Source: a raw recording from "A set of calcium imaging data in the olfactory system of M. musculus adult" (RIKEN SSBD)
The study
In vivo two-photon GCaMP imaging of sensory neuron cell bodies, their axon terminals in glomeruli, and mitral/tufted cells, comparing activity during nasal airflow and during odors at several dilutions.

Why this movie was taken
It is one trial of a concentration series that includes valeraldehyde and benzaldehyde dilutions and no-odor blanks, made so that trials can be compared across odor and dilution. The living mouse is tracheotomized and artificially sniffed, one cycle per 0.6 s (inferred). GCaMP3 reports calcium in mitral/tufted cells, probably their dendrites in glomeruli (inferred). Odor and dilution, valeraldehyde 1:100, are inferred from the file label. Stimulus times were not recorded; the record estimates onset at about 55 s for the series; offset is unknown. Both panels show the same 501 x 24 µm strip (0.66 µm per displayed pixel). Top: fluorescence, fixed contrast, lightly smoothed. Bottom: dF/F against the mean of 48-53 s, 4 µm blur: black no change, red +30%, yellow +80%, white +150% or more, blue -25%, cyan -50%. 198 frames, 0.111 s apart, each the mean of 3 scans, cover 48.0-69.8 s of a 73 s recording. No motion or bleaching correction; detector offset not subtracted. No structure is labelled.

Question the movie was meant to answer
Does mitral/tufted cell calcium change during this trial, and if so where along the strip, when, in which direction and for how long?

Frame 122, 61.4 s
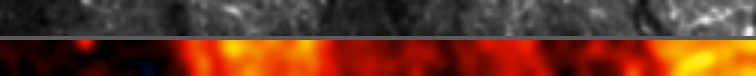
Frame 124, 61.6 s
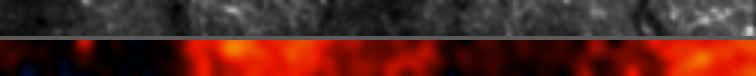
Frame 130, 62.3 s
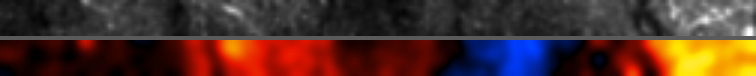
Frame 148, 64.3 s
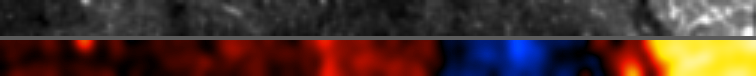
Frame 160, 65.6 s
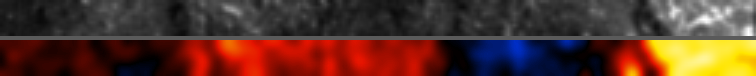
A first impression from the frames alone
The right end runs down during the odor, then is driven up again after the probable offset and holds a more tonic plateau. Seen in frames and measured in the notes: sniff peaks fall from about 145% at 56.5 s to 74% at 61.3 s, and calcium steps down to 36% at 61.6 s. It then climbs to 87% by 61.9 s and about 100% by 64.3 s, and still swings between about 80 and 99% at 69.7 s. The late peaks exceed the last peaks before the step, so this is not a leftover of a decaying response. The swing per sniff is only about 15-20 points late, against roughly 40 points around 58.3-58.6 s, although the mean is lower, so ceiling of the indicator is a poor explanation. Inference: either retained odor drives receptors now relieved of adaptation or of excess concentration, or the tufts enter a self-sustained plateau (mitral, external tufted and interneuron circuits) only partly coupled to sniffing. The notes report that the 1:300 and 1:900 trials also stay high but decline sooner, which fits a dose-dependent after-response.

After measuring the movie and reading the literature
Scent response dips, then climbs back at odor end
In one trial with a strong odor, one spot of a mouse's smell centre ran down while the odor was probably on, climbed back when it probably ended, and stayed high for about eight seconds with little sniff-by-sniff flicker, perhaps because odor lingered in the nose, which was not tested.

The decisive tests could not be run: there is no valve signal, odor sensor, axon imaging or airflow change, and no second 1:100 trial. The cause below is therefore inference.

What is seen is solid in one trial of one mouse. The right end of the strip, probably one glomerulus, reaches sniff peaks near 144% and runs down to 74% by 61.3 s. Its sniff-averaged level bottoms at 56% at 61.5 s, regains 83% within about a second, creeps to 94% by 65 s and is near 87% at the end. The quoted 36% is a sniff trough. Sniff swing relative to fluorescence falls from about 0.25 to 0.10 in 4 of 4 blocks. Sniffing had not stopped, because region B still swings at or above baseline. Averaging did not cancel the swing, because 65 patches stay in phase and weaken individually. Drift is below one pixel, and 1:300 swings more at similar or higher fluorescence, so focus and indicator ceiling are poor explanations.

Repetition is partial. An after-response occurs in 3 of 3 valeraldehyde trials, a clear rebound in 2 of 3, recovery above the pre-offset level and a tonic plateau in 1 of 3. Blank and benzaldehyde 1:8100 show none (0 of 2). Offset near 61.3 s is inferred from drops in other glomeruli and the end of weak responses in those two control trials.

The dose order is suggestive. Levels just before offset are 73, 113 and 123% for 1:100, 1:300 and 1:900, and rebounds are 38, 20 and 5 points. I favour retained odor acting on overdriven receptors or glomerular input that partly recovers as odor thins. The late 1:100 sniff phase resembles that during odor rather than baseline, which fits continued odor drive.

Several results limit this. The whole-region delay between the 1:300 and 1:900 decays is about 4.2 s, as washout would give, but individual blocks range from 1.8 to 5.4 s, and late scaling fits almost as well. The 1:100 plateau is lower and less modulated than 1:300, so washout alone is insufficient. Neighbours C, A and D fall around the time E rises, so release from inhibition remains possible. At 1:300 these neighbours were weak but D was at 19%, and at 1:900 D fell with little rebound in E. A self-sustained plateau is not excluded but has no specific support.

The nearest paper opened is PMC13066794, which reports post-odor, inverted activity in mitral/tufted glomeruli at fixed concentrations. What remains new is a single dose series in one glomerulus with dose-ordered run-down and recovery. The source paper could not be read, so it may already show this.

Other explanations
1. Release from lateral or presynaptic inhibition at offset, about 0.2 as main cause. FOR: C falls 52 to -14 and A 51 to 31 as E rises at 1:100; disinhibition is proposed for OFF responses in PMC13066794. D, the nearest neighbour, also falls in all three doses (20 to 3, 19 to 10, 19 to 13). AGAINST: at 1:300 A, C and D are weak (11, 7, 19) yet E rebounds 20; D falls also at 1:900, where E hardly rebounds. Glomeruli outside the strip are unseen.
2. Self-sustained plateau partly uncoupled from sniffing, about 0.08. FOR: swing falls while airflow continues. AGAINST: after-responses in 2 of 2 other doses stay sniff-locked and decay, E keeps an odor-like phase, and tonic sensory drive would look the same.
3. Slow release from the delivery line, or delivery continuing, about 0.15. Line and mucus retention cannot be separated here. AGAINST unchanged delivery: C and A fall together near 61.3 s.
4. Focus, drift, bleaching, ceiling or averaging, under 0.02: subpixel shift, neighbours do not brighten with E, 1:300 swings more at higher F, patch coherence 0.98-0.99.

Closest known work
Nearest: PMC13066794 (opened in part). Same: mitral/tufted glomerular calcium in mice, post-odor activity for seconds, rebound after suppression mentioned, inverted OFF as in region C. Differs: E is strongly ON and recovers in the same direction; that paper uses fixed concentrations and names concentration scaling as untested. What is left as new: one dose series in one glomerulus with dose-ordered run-down and recovery, plus a 1:100-only loss of swing.
PMC3578271 (opened in part): OFF calcium responses in juxtaglomerular neurons. Differs: separate OFF cells, not recovery of an ON glomerulus.
PMC6397952 (opened in part): mitral/tufted coding of concentration steps. Differs: per-sniff change signal, no 8 s plateau.
PMC3610170 (opened in part): habituation across sniffs; offset responses from sniff bursts. Differs: sniff rate is fixed here.
PMC4585128 (abstract read; opened, keyword search empty): habituation after 30 s odor attributed to reduced peripheral input.
PMC4672005 (opened, keyword search found only methods): adaptation and concentration in mitral/tufted cells.
PMC9352350 (opened in part): precautions against odorant adsorption between odor sets.
Not opened: Patterson et al. 2013 'odor afterimage', cited in PMC13066794.

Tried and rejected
Motion or focus (at most 0.9 px). Saturation (at most 1.7% of pixels). Indicator ceiling (1:300 swings more at similar F). Spatial averaging of out-of-phase patches (coherence 0.98-0.99). The mean of 3 scans (0.111 s) shortens a 0.6 s swing only slightly and equally in every trial. Stopped sniffing (B still swings). A single patch (4 of 4 blocks rebound; some small spots do not). A memoryless concentration curve (fails on the 1:100 level and swing). My earlier use of a fixed 4.2 s delay as strong evidence: blocks give 1.8-5.4 s, so it was downgraded. My earlier statement that neighbours were nearly silent at 1:300 was also too strong: D was at 19%.

